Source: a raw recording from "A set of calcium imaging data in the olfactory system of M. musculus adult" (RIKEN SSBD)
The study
In vivo two-photon GCaMP imaging of the adult mouse olfactory system (sensory neuron cell bodies, their axon terminals in glomeruli, and mitral/tufted cells), comparing activity during nasal airflow and during odors.

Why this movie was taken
It is one of several repeat trials of field anterior4, filmed at airflow rates including 50, 100 and 300 so that trials and rates can be compared. This is rate 100 (probably mL/min), trial 2. The labelled structures are mitral/tufted cell dendrites in olfactory bulb glomeruli; the GCaMP variant is not recorded. Both panels show the same 509 x 509 µm field (1.99 µm per pixel). Left: fluorescence in gray, lightly smoothed. Right: dF/F against the 0-9 s mean, 4 µm blur; black no change, red +30%, yellow +80%, white +150% or more, blue -25%, cyan -50%. Frames are 0.429 s apart (3-frame running mean), 0.0 to 44.2 s of a 45 s recording. Stimulus times are not recorded; onset at about 13 s is only inferred from sampled trials of the series, and the offset is unknown. There is no breathing trace and no motion or bleaching correction; single sniffs are not resolved, and fast flicker or banding may be aliasing.

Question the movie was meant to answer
Does calcium signal in the mitral/tufted dendrites change with nasal airflow at this rate, and if so where, when and in which direction?

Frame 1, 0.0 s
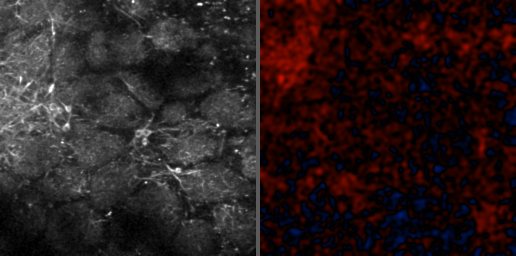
The mitral and tufted cells seen here are the output neurons of the olfactory bulb, and their GCaMP-filled dendrites branch inside glomeruli, the rounded neuropil units separated by darker gaps. Fine processes fill many of these units, most densely in one brightly labelled group. Small ring-like somata with dim nuclei sit at the borders of this group and between other glomeruli, and are probably external or superficial tufted cells. In the mouse, each glomerulus collects axons from sensory neurons expressing one odorant receptor. Their glutamate excites the dendrites, while periglomerular and other interneurons restrain both the sensory terminals and the output cells. Other work reports that many sensory neurons also respond to mechanical pressure, and that airflow alone drives sensory axons in about half of glomeruli (PMC13116878). This trial tests what the output cells do at rate 100.

The network now appears to be in its resting, spontaneously active state. Calcium is close to the 0-9 s mean across most glomeruli, with a weak mixture of small rises and falls that is largely noise. The tufts in the upper left, just above the densely labelled group, sit about 12% above their mean and the dense group itself only 2-5%. Because the whole field is also slightly high, a start-of-recording imaging transient is as likely as breathing-driven input. Brightness at rest reflects labelling as well as calcium, so it does not rank glomeruli by activity, and the uncorrected detector offset makes changes in dim glomeruli look smaller than they are.

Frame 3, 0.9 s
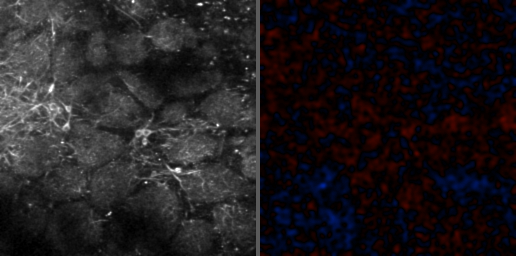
The upper-left tufts, just above the densely labelled group, settle from about 12% above their mean to about 2% within 0.9 s, passing 8% at 0.4 s. Calcium clearance after a burst that began before recording would be fast enough for this. However, the field as a whole also falls by about 3% in the same second, and repeat trials of this field begin with the same kind of brief, widespread excess. Part of this fall is therefore probably an early imaging transient, such as fast initial bleaching or settling of the preparation, with at most a small calcium component where it is strongest.

Elsewhere, glomeruli stay near rest. Some lower ones dip by 2-4% while a band across the middle sits slightly high. These weak differences could be breathing-phase activity sampled at different scan times, so they are not evidence of inhibition. Nothing here can be assigned to the airflow stimulus, whose inferred onset is much later.

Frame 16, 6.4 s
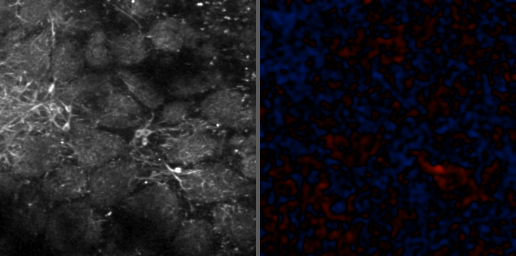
A single juxtaglomerular cell, probably an external tufted cell, raises its calcium while the glomeruli around it stay near rest. Its bright soma, at the lower-middle border between glomeruli, averages about 16% below its mean at 2.6-3.0 s, crosses the mean near 4 s and reaches about 16% above at 5.6-6.0 s. By 6.4 s the soma is already weakening as its processes turn faintly positive, while the adjoining tuft is still within about 2% of its mean, so the visible signal leads in the soma. External tufted cells burst rhythmically on their own in other work (PMC5776129), so spikes probably open voltage-gated calcium channels in soma and dendrite. Local synaptic drive or a slight focus shift is possible, although the tissue shows no measurable sideways movement in this interval.

A soma in the neighbouring cluster rises more briefly, at 3.4-4.7 s. A weak lower-middle patch at 1.3-1.7 s is gone by 2.6 s, within baseline fluctuation. The upper-left tufts drift 2-3% below their mean, so slow settling may explain more of their earlier fall. All this precedes the inferred airflow onset.

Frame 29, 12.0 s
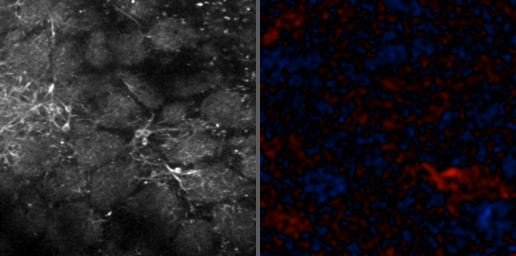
The glomerulus beside the juxtaglomerular cell holds a weak calcium rise as a unit. Its tuft averages about 5% above its mean from 7.3 s, slips to 3% at 8.2 s, peaks near 8% at 9.9 s and remains at 5% at 12.0 s, with the thick process at 7-12%. This probably reflects shared sensory input or dendritic glutamate and gap-junction coupling among sister cells, with repeated firing outpacing calcium clearance. The soma does not simply hold: it falls below its mean near 7.7 s, rises again to about 14% at 9.4 s and returns to its mean near 11.2 s. Such pulses about 3.4 s apart could be slow rhythmic bursting, or faster breathing-locked firing aliased by the slow scan.

Other units act briefly and at different times: a lower-left glomerulus climbs to about 13% at 9.0 s, part of the central soma cluster rises at 9.4 s, and an upper-left corner glomerulus reaches about 7% at 9.4-10.3 s. The glomerulus below the active one dips by only 3-5% from 9.4 s, too little to claim inhibition. A separate dip at 7.3 s lies in another unit, beneath the lower-middle glomeruli. This remains spontaneous or breathing-related activity if airflow starts near 13 s.

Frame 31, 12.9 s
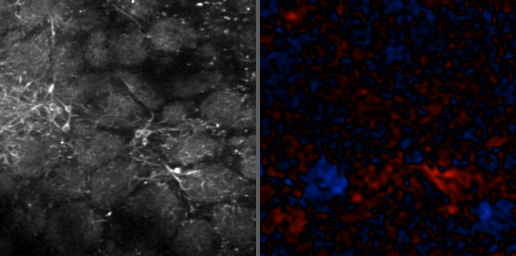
One glomerulus in the lower left is losing calcium as a unit: from 4% below its mean at 12.0 s to about 8% below by 12.4-12.9 s, ending sharply at its border. This is the same glomerulus that rose to about 13% near 9 s, so its mitral/tufted dendrites swing both ways at rest. A drop below the mean implies that they had been holding some calcium. Their tonic drive has probably been reduced, either by weaker sensory glutamate release or by periglomerular and short-axon cells acting on the terminals or dendrites, so calcium is cleared faster than it enters. Adjacent glomeruli do not dim with it, which argues against bleaching or a broad focus shift.

The neighbour toward the active glomerulus rises to about 5% by 12.9 s, too little to call a response yet. The active tuft stays about 5% raised, more along its thick process, while the glomerulus below it remains about 5% low. This could be the first airflow effect, but the dip's early start and its absence at this time in repeat trials make spontaneous change more likely.

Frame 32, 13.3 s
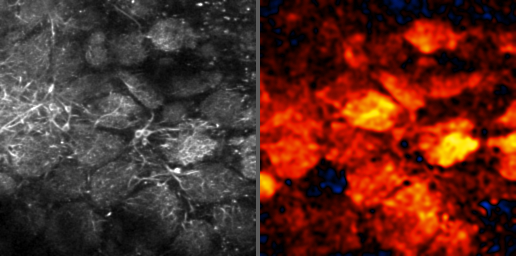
Many glomeruli now receive strong excitation at nearly the same moment, matching the inferred airflow onset; repeat trials of this field show the same rise within about one frame of this time. Within one frame step, mitral/tufted dendrites go from near baseline to about 60-70% above it on average in the strongest central and right-of-centre units, and to about 20-40% in many others, including the densely labelled group. Sensory neurons activated by the airflow probably release glutamate onto these tufts, opening receptor and voltage-gated calcium channels, while coupling among sister dendrites helps recruit whole units. The three-frame mean blurs the exact onset and peak.

The response differs between neighbours, and several rises stop at glomerular borders, so a broad focus change alone cannot explain it. The previously active tuft gains only a little, from about 5% to 10-12%, and the lower-left dipping glomerulus climbs from about 8% below its mean almost to baseline. Both therefore probably receive some excitation, but much less than their neighbours. Because the lower-left dip began before this synchronous rise, it was probably spontaneous rather than the first airflow effect I considered.

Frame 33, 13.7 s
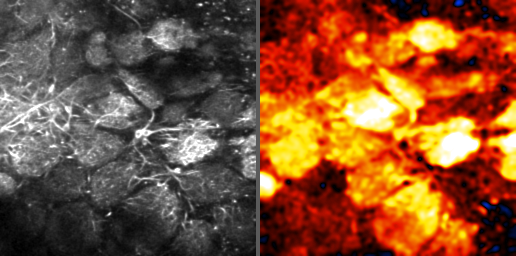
The airflow-linked excitation is still building, and the dendrites are gaining calcium faster than they can clear it. The two strongest glomeruli, central and right-of-centre, roughly double to about 130% above their mean, with cores at the 150% display limit. The densely labelled group more than doubles to about 60-80%, and the narrow glomerulus beside the central one reaches about 90%, more in its brightest part. The ranking among units is largely unchanged, so each glomerulus probably has its own gain, set by how many of its sensory neurons the airflow drives and by local inhibition. The three-frame mean would turn even an abrupt step into such a ramp, so the true rise may be faster.

Calcium also rises in the process linking the narrow glomerulus to the central somata, suggesting that the tufted cells there are recruited through their dendrites.

The lower-left glomerulus that had dipped is now itself slightly excited, at about 9% above its mean, and the formerly active tuft reaches only 11-18%, so excitation is broad but strongly graded. The upper-left tufts rise by about 25%, which may be weaker input or out-of-focus light.

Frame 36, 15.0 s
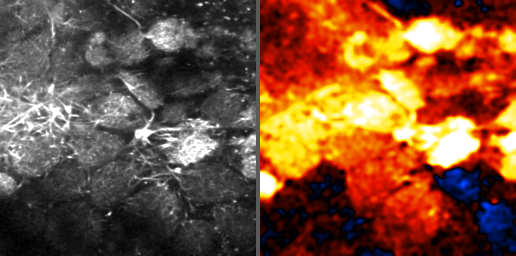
The shared excitation now splits into different time courses. Most responding tufts peak at 14.2-14.6 s, then the lower-middle glomeruli fall from about 75-85% to 30% above their mean by 15.0 s. The right-of-centre and upper bright glomeruli stay near 130-140% with cores at the display limit, while the central one only begins to fall. Fast losers probably receive a brief onset volley followed by receptor adaptation or feedback inhibition, whereas the others keep enough drive to offset calcium clearance.

Two glomeruli below the strongest right-of-centre unit respond in two phases. They rise by only 5-10% until 14.2 s, fall just below their means at 14.6 s and reach about 8-9% below by 15.0 s. Their delay and sharp borders fit interneuron inhibition recruited by active neighbours. Reduced sensory glutamate release is at least as likely, since in other work suppressive calcium responses of these cells were nearly always matched by a drop in glutamate (PMC8059884). The lower-left glomerulus also turns over, from 15% at 14.2 s to about 3%.

The central tufted somata reach about 135% by 14.6 s and nearly hold it as the adjoining central tuft declines, perhaps because somata clear calcium more slowly. Somata and branches in the densely labelled group also stand out more, so a slight focus shift may contribute.

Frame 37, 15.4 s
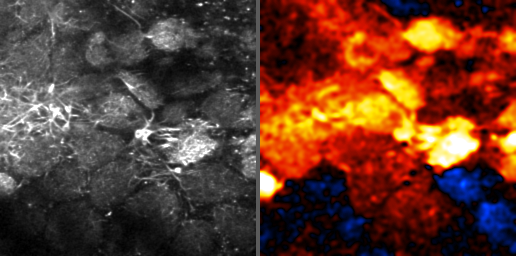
Calcium clearance now outpaces entry in most responding glomeruli, so the onset excitation is waning across the network. Within one frame step, the densely labelled group falls from about 80% to 45-50% above its mean, the lower-middle tufts to about 12-15%, and the upper bright glomerulus from about 130% to 80%. The upper glomerulus therefore declines later rather than holding its drive, as I suggested. Receptor adaptation, feedback inhibition or the end of a breath-linked input could each cause this. The end of the airflow is a poorer explanation: in a trial of this same field at rate 300, many of these glomeruli stay excited until about 24 s, so the air is probably still flowing if its duration was the same.

The core of the right-of-centre unit and the small left-edge glomerulus stay at 150% or more, though the display limit could hide a decline. The right-of-centre margin and the central somata are already falling.

The two right-hand glomeruli sink to about 11-13% below their means, and the lower-left one goes just below its mean again. Reduced sensory release or inhibition probably outlasts the excitation there.

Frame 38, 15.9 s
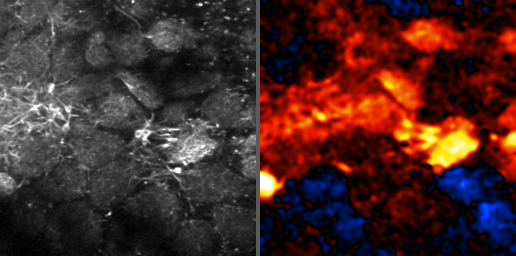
Most glomeruli keep clearing the calcium gained at airflow onset. The central glomerulus and the densely labelled group roughly halve in one frame step, to about 37% and 20-25% above their means, and the upper bright glomerulus falls to about 37%. A drop this fast approaches the speed of GCaMP decay, so their excitatory drive has probably mostly stopped rather than slowly adapting.

The right-of-centre core now falls visibly below the display limit and its tuft averages about 85%, so its output dendrites are declining too, only later. The small left-edge glomerulus stays highest, near 130% with its core still at the limit, probably because its sensory input continues. One soma in the dense group still stands near 100% but is falling as well. In contrast, the bright juxtaglomerular soma rises from about 27% to 34%, and a small elongated structure above the lower-left glomerulus turns up slightly, so a few single cells are gaining calcium while the tufts lose it.

The dip persists at about 12-13% in the two right-hand glomeruli and becomes clearer across the lower left, at 3-5%. Fading excitation may be unmasking lasting inhibition or reduced tonic input there. The weak upper-left rise ends near baseline.

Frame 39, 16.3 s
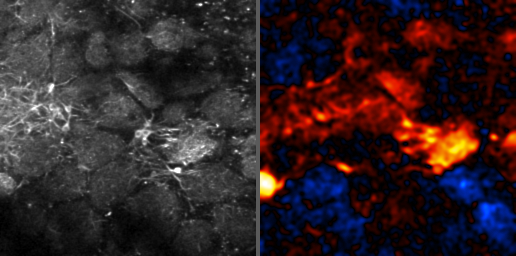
Calcium clearance now reaches even the slowest tufts, so the onset excitation is ending across the whole network. The right-of-centre tuft falls to about 55% above its mean, the narrow glomerulus to about 20%, and the densely labelled group to about 5-10%. The small left-edge glomerulus still leads at about 110%, but its core leaves the display limit, so its input is probably fading too.

Within the dense group and central glomerulus, diffuse tuft signal drops faster than that of a few somata and processes, which now stand out. Thicker compartments have less membrane per volume and probably clear calcium more slowly. That cannot explain the bright juxtaglomerular soma or the elongated structure above the lower-left glomerulus: both are still climbing, to about 37% on average, so these single tufted cells are probably firing on their own schedule.

Part of the upper-left tufts drops about 7% below its mean, so the weak undershoot there now looks real. The lower-left dip deepens to about 8%, while the right-hand one holds near 13%, consistent with inhibition or reduced sensory release outlasting the excitation.

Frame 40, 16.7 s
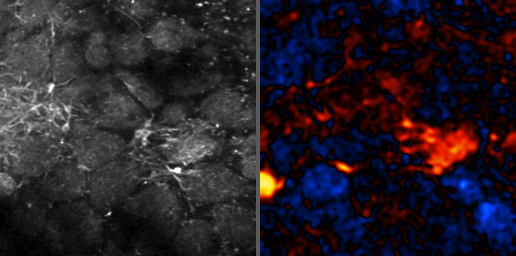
Most excited tufts are now returning to rest, and some overshoot below it. The densely labelled group and the narrow glomerulus fall to between about 1% below and 8% above their means, and the right-of-centre tuft roughly halves to about 30%. The glomeruli just below the dense group slip about 3% below and the upper-left tufts about 5%, which could be lasting inhibition or reduced sensory release after adaptation. Slow bleaching could contribute to such small dips.

Calcium persists in a few compartments. The left-edge glomerulus still holds about 85%, down from 110%. A small elongated structure at the border above the dipping lower-left glomerulus, probably a tufted soma or thick dendrite, has climbed since 15.4 s, from about 45% to nearly 80% at its brightest point, while neighbouring tufts dip. The bright juxtaglomerular soma below the right-of-centre tuft also rises, to about 40%. Slow clearance cannot raise calcium, so renewed firing of these cells is the better reading; the tissue shift measured now is too small to produce it.

The right-hand dip holds near 11-13%, and the lower-left one reaches about 11% in its upper glomerulus.

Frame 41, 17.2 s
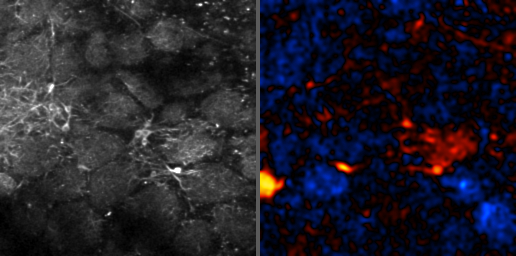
The right-of-centre tuft is now mostly clearing leftover calcium, with little new excitation. It roughly halves again, from about 30% to 15% above its mean, after similar fractional losses in the two previous steps. Such a near-exponential fall, losing half about every 0.4 s, is expected when drive has stopped and calcium extrusion plus GCaMP unbinding set the pace. A compartment in the central soma cluster fades less. The bright soma on the tuft's lower edge does not fade at all: it holds about 41% after climbing since 15.0 s, so that cell is probably still firing.

The elongated structure above the dipping lower-left glomerulus likewise edges up, to over 80% at its brightest point. The left-edge glomerulus declines from about 85% to 70%, losing only about 15% of its signal per frame. That is too slow for the passive decay seen in the right-of-centre tuft, so some sensory input there probably persists.

The densely labelled group is at baseline except for a few processes. Weak dips of a few percent spread among other glomeruli, where bleaching could contribute, while the right-hand dip remains locally stronger and bounded.

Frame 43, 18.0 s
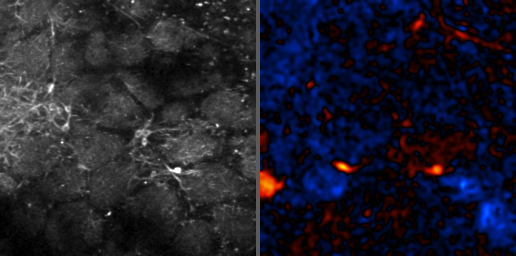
The mitral/tufted network is nearly back at rest, and even the longest-lasting tuft response is giving way. The left-edge glomerulus falls from about 70% to 43% above its mean, so the input I thought was persisting is weakening. The right-of-centre tuft drops to about 4%, its residual calcium almost cleared, and the small central soma signal fades with it.

The bright soma below that tuft and the elongated structure above the dipping lower-left glomerulus are on a plateau instead, at about 42% on average and 80% at the brightest point respectively. Both climbed while the tufts were decaying, and similar late humps appear in these structures in some repeat trials. Continued firing of single tufted cells, out of step with their glomeruli, therefore explains them better than slow clearance. A thin upper-right process shows paired rises and dips that fit a lateral shift of about half a micrometre, too small to create the two strong signals.

The two right-hand glomeruli remain about 13% below their means and the lower-left one about 10%, without deepening, so reduced drive or inhibition has outlasted most excitation. The upper-left and dense-group tufts sit 5-7% low, too diffuse to separate from bleaching within this trial alone.

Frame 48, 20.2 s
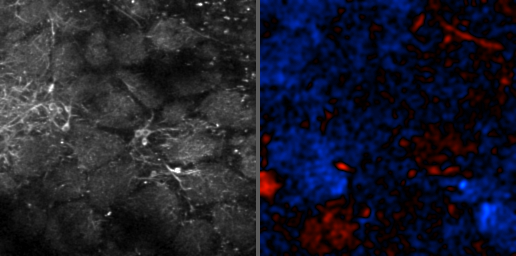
One lower-left glomerulus, below the dipping one, gains calcium slowly as a unit while the rest of the network stays near rest. Its tuft climbs from about 2% to 6% above its mean over 2 s, having been slightly below it at 16 s. This is much slower than the onset response, and the same slow climb follows onset in the other rate-100 trials. A slowly growing sensory input or release from inhibition during the airflow is therefore more likely than chance firing. The neighbour above it dips further, from about 10% to 13% below its mean, and more broadly, which could reflect lateral inhibition or reduced tonic input, though a slow focus drift could add to such small opposite changes.

The late compartments are finally clearing. The left-edge glomerulus falls to about 20% by 19.3 s and then levels off, suggesting a little residual drive. The elongated structure falls to about 12% on average and the bright soma to about 10%, both turning down after 18.5 s. Their fading while the small lateral shift largely remains makes displacement a poor explanation and fits firing that has stopped. The right-hand dip holds at about 10-12%.

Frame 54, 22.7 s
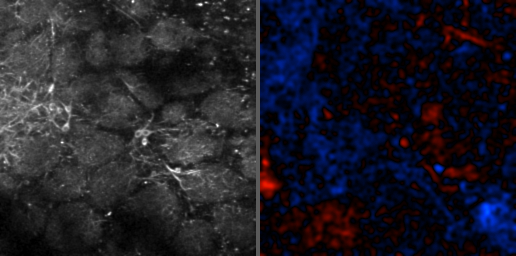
The dipping lower-left glomerulus is regaining its resting calcium: its tuft climbs from about 13% below its mean to 3% below by 21.9 s, then holds near 5%, so tonic input is probably returning or inhibition lifting. The glomerulus below it stays about 6-9% raised throughout this recovery, so lateral inhibition from that neighbour looks a poorer explanation for the dip than I suggested. The elongated structure on their border fades to baseline by about 21 s, consistent with finished calcium clearance.

The reduced calcium has not returned everywhere. The lower right-hand glomerulus stays about 12% below its mean while the one above it moves from 10% below to near baseline, which suggests separate local control of each unit. The upper-left tufts also remain 5-7% low.

The small glomerulus above the right-of-centre tuft gains about 8% as a unit from 21.9 s, probably spontaneous or breathing-related input. The left-edge glomerulus holds steady near 19%, supporting a sustained residual drive rather than slow clearance. Paired rises and dips at the bright soma probably reflect slight movement.

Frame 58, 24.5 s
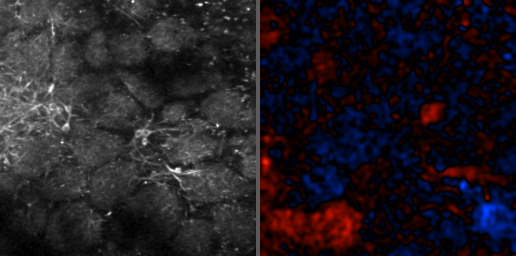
Several glomeruli change together at about 23.6-24.5 s, which is probably the response to the airflow ending. The lower-left glomerulus at the tissue edge climbs from about 1% to 10% above its mean, joining its neighbour, which goes from 6% to 13%. The left-edge glomerulus, flat near 19% since 19.3 s, halves to about 9%, as expected when its last sustained drive is removed. The upper-left tufts return from about 5-7% below their mean to baseline, so their dip was a reversible response and not bleaching. Repeat trials support a stimulus-locked event: the edge glomerulus takes off within one frame of the same time in every rate-50 and rate-100 trial examined, and at rate 300 the sustained excitation collapses then. Rises at stimulus end occur in about 2% of glomeruli in other work with odors (PMC3578271). Release from inhibition or rebound after reduced input could produce them here.

The small glomerulus above the right-of-centre tuft dips to 5%, then reaches about 12%, on its own schedule. The glomerulus above the lower-left pair stays about 5% below its mean, unchanged by its neighbours' rise, so lateral inhibition between them finds no support. The lower right-hand glomerulus still sits about 11% low.

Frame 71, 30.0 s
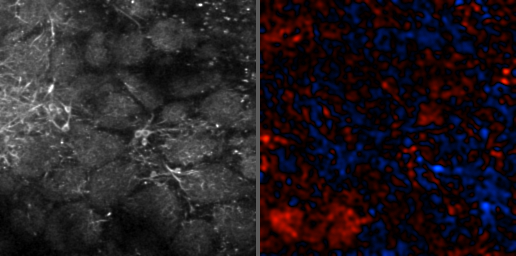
The lower-left pair of glomeruli completes its late calcium rise and then starts to separate. Both tufts peak at about 17% above their mean near 25.7 s. The inner one then becomes patchier and falls to about 9% by 30.0 s, while the one at the tissue edge keeps about 12%. A rise lasting this long needs continuing calcium entry, probably from sensory input or repeated firing of coupled sister cells, and the split suggests separate drive to each unit. Because the edge unit's take-off near 24 s recurs across trials, this is probably a sustained after-response to the airflow ending rather than a spontaneous bout.

Other reduced units also recover. The glomerulus above the pair goes from 5% below its mean to baseline, the lower right-hand one from about 11% to 4% below, and the upper-left corner tufts move to 5-8% above. The left-edge glomerulus drains to baseline by about 28 s. All this fits the network relaxing toward rest once its drive has changed.

The small glomerulus above the right-of-centre tuft holds about 10-12% until 29 s, then begins to fade. At about 30 s the whole field steps sideways by roughly a micrometre, so the fine paired rises and dips along thin processes from then on are unreliable.

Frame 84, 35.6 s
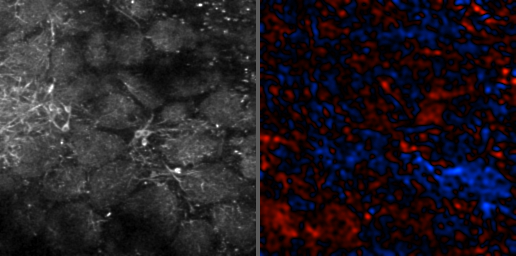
The tuft beside the bright juxtaglomerular soma, the upper of the two right-hand glomeruli that dipped after onset, is losing calcium as a unit. The dip is mainly along its thick process until about 32.6 s, then spreads: the tuft averages about 10% and the process about 17% below their means by 35.6 s. This reverses the near-recovery I described at 22.7 s, while the glomerulus below has almost recovered. Interneuron inhibition or lost tonic drive could do this. However, this is probably the tuft that fired before airflow, raising its 0-9 s reference, so it may simply be falling quiet. The sideways step near 30 s could account for roughly a third of the fall along the process, but for almost none of the tuft's dip.

The juxtaglomerular soma, now mostly below its mean, pulses about every 4 s, with peaks near 32.6 and again toward 36 s. Slow rhythmic bursting or aliased breathing-locked firing could explain that.

The lower-left pair is only weakly raised, at about 6-10% since 31 s, so its late drive has waned. The small glomerulus above the right-of-centre tuft returns to about 10% after weakening to 3-5% near 33.5 s, suggesting fluctuating input rather than the final fade I reported.

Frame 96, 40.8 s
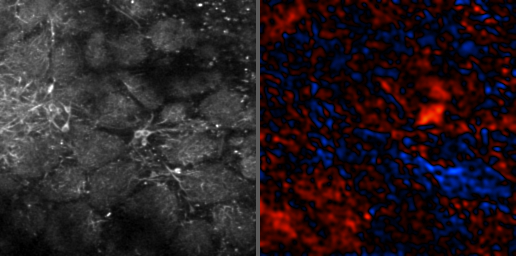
The small glomerulus above the right-of-centre tuft is being driven again. Its dendrites hold about 10% above their mean until 39.5 s, then climb to about 27% by 40.8 s, nearly 40% in their brightest part, and fill the unit. The unit just above it rises more weakly, to about 13%. At the same time the glomerulus above the lower-left pair gains about 10% and the upper-left corner about 5%, so several units probably share a breathing-linked or spontaneous sensory input, scaled by each one's gain. A slight focus shift could add to the weak, widespread part, but not easily to the compact strong one.

The inner member of the lower-left pair weakens to about 3-4% by 36.5-37.8 s, then regains 10% by 39.5 s, while the edge one holds 9-12% throughout. The waning I described was therefore partly a fluctuation in the drive to one unit.

The tuft beside the juxtaglomerular soma stays about 10% below its mean, deepest near 38 s along its thick process at 19%, and eases slightly later. The soma itself dips to 28% below at 38.6 s within its slow pulsing. This fits sustained inhibition or its pre-airflow firing having stopped.

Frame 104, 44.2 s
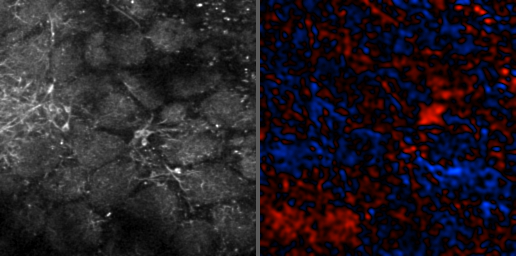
The driven small glomerulus above the right-of-centre tuft loses calcium slowly, from about 27% to 15% above its mean at 43.3 s, then back to 20% by 44.2 s. That is far slower than the passive decay seen after the onset volley, so some excitatory input probably continues. The weak rise shared with the glomerulus above the lower-left pair fades by 41.6 s, as expected for a brief common input. In the lower-left pair, the inner tuft dims to about 5% by 42.1 s and refills to 8-9% while the edge one stays at 10-13%, which again suggests separate drive.

The lower part of the densely labelled group slips about 5% below its mean at the end; fluctuating input, breathing or the field's small displacement could do this. The tuft beside the juxtaglomerular soma becomes slightly shallower, at about 7% below, but its thick process stays near 17% low.

In this trial, then, airflow onset excited many glomeruli transiently and left a few below their means. A second, weaker set of changes near 24 s probably marks the airflow ending. The later, unsynchronised changes after about 30 s cannot be assigned to it.

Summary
Mitral and tufted cells send dendrites into glomeruli, where sensory axons excite them and local interneurons restrain them. Their GCaMP signal follows calcium entry during this drive and its later clearance. Before the inferred airflow onset, most glomeruli stayed near rest, though the tuft beside one juxtaglomerular soma was weakly active (5-8%) from about 7 to 12 s. At 13.3 s many glomeruli gained calcium almost together. By 14.2 s about three quarters of the field was more than 20% above its mean, and the strongest units reached the 150% display limit. Lower-middle tufts had halved by 15.0 s, the central, upper and densely labelled ones by 15.4-15.9 s, and the right-of-centre tuft by 16.3 s. The left-edge glomerulus halved only at 17.2 s and then held a plateau near 20% until 23.6 s. Two right-hand glomeruli rose briefly, then fell to about 12% below their means from 14.6 s, and a lower-left one followed from 15.4 s. Two small structures, including the juxtaglomerular soma, instead climbed again between 15.4 and 18 s. Near 24 s the lower-left edge glomerulus rose, the left-edge plateau ended and the upper-left tufts recovered together. Later changes, to 44.2 s, were weak and unsynchronised.

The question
Yes, with limits. A strong calcium change follows airflow at rate 100: the 13.3 s frame shows rises in many glomeruli, strongest in the central and right-of-centre units, and by 16.3 s most have decayed while a few dip below their means. The main direction is a brief increase, with smaller, longer decreases of about 8-13% in a few units. Five other trials of this field rise at the same time, to within about one frame, so stimulus locking is much safer than from this trial alone. The onset is still inferred, and without a breathing trace, air cannot be separated from a change in sniffing.

The offset is probably near 24 s. In every rate-50 and rate-100 trial examined, the lower-left edge glomerulus reaches half its late rise at 24.5 s, and in a rate-300 trial sustained excitation collapses between 23.6 and 24.9 s. The decay by 16-17 s at rate 100 therefore probably happened while air was still flowing. Only one trial each at rates 50 and 300 was compared, so rate dependence remains preliminary. Border-limited patterns argue against focus change as the main cause, and the roughly one-micrometre sideways step near 30 s came long after.

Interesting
1. Glomeruli share an onset but decay differently. The lower-middle tufts lost most of their signal by 15.4 s, while the left-edge unit kept a plateau until about 24 s. At rate 300 many more units were sustained. Receptor types may adapt differently, or inhibition may vary. I am confident of the difference, not its cause. Imaging sensory terminals and output dendrites together, with recorded airflow timing, would separate these.

2. The lower right-hand glomerulus dipped beside excited neighbours, stayed about 12% low to 24 s and recovered by about 31 s. It dips in the other trials too, to different depths, so I am fairly sure the dip is real. In other work suppressive responses of these cells nearly always accompany reduced glutamate (PMC8059884), so lost sensory input may explain it better than lateral inhibition. Glutamate imaging and local GABA receptor blockade would test it.

3. The tuft active before airflow responded weakly at 13.3 s, dipped, recovered and later fell about 10% below its mean, more along its thick process. The same tuft is among the most variable between trials. A spontaneous bout may have ended and left a raised reference, or its input may have fallen. I have low confidence in either. No-airflow trials and a longer baseline with a breathing record would help.

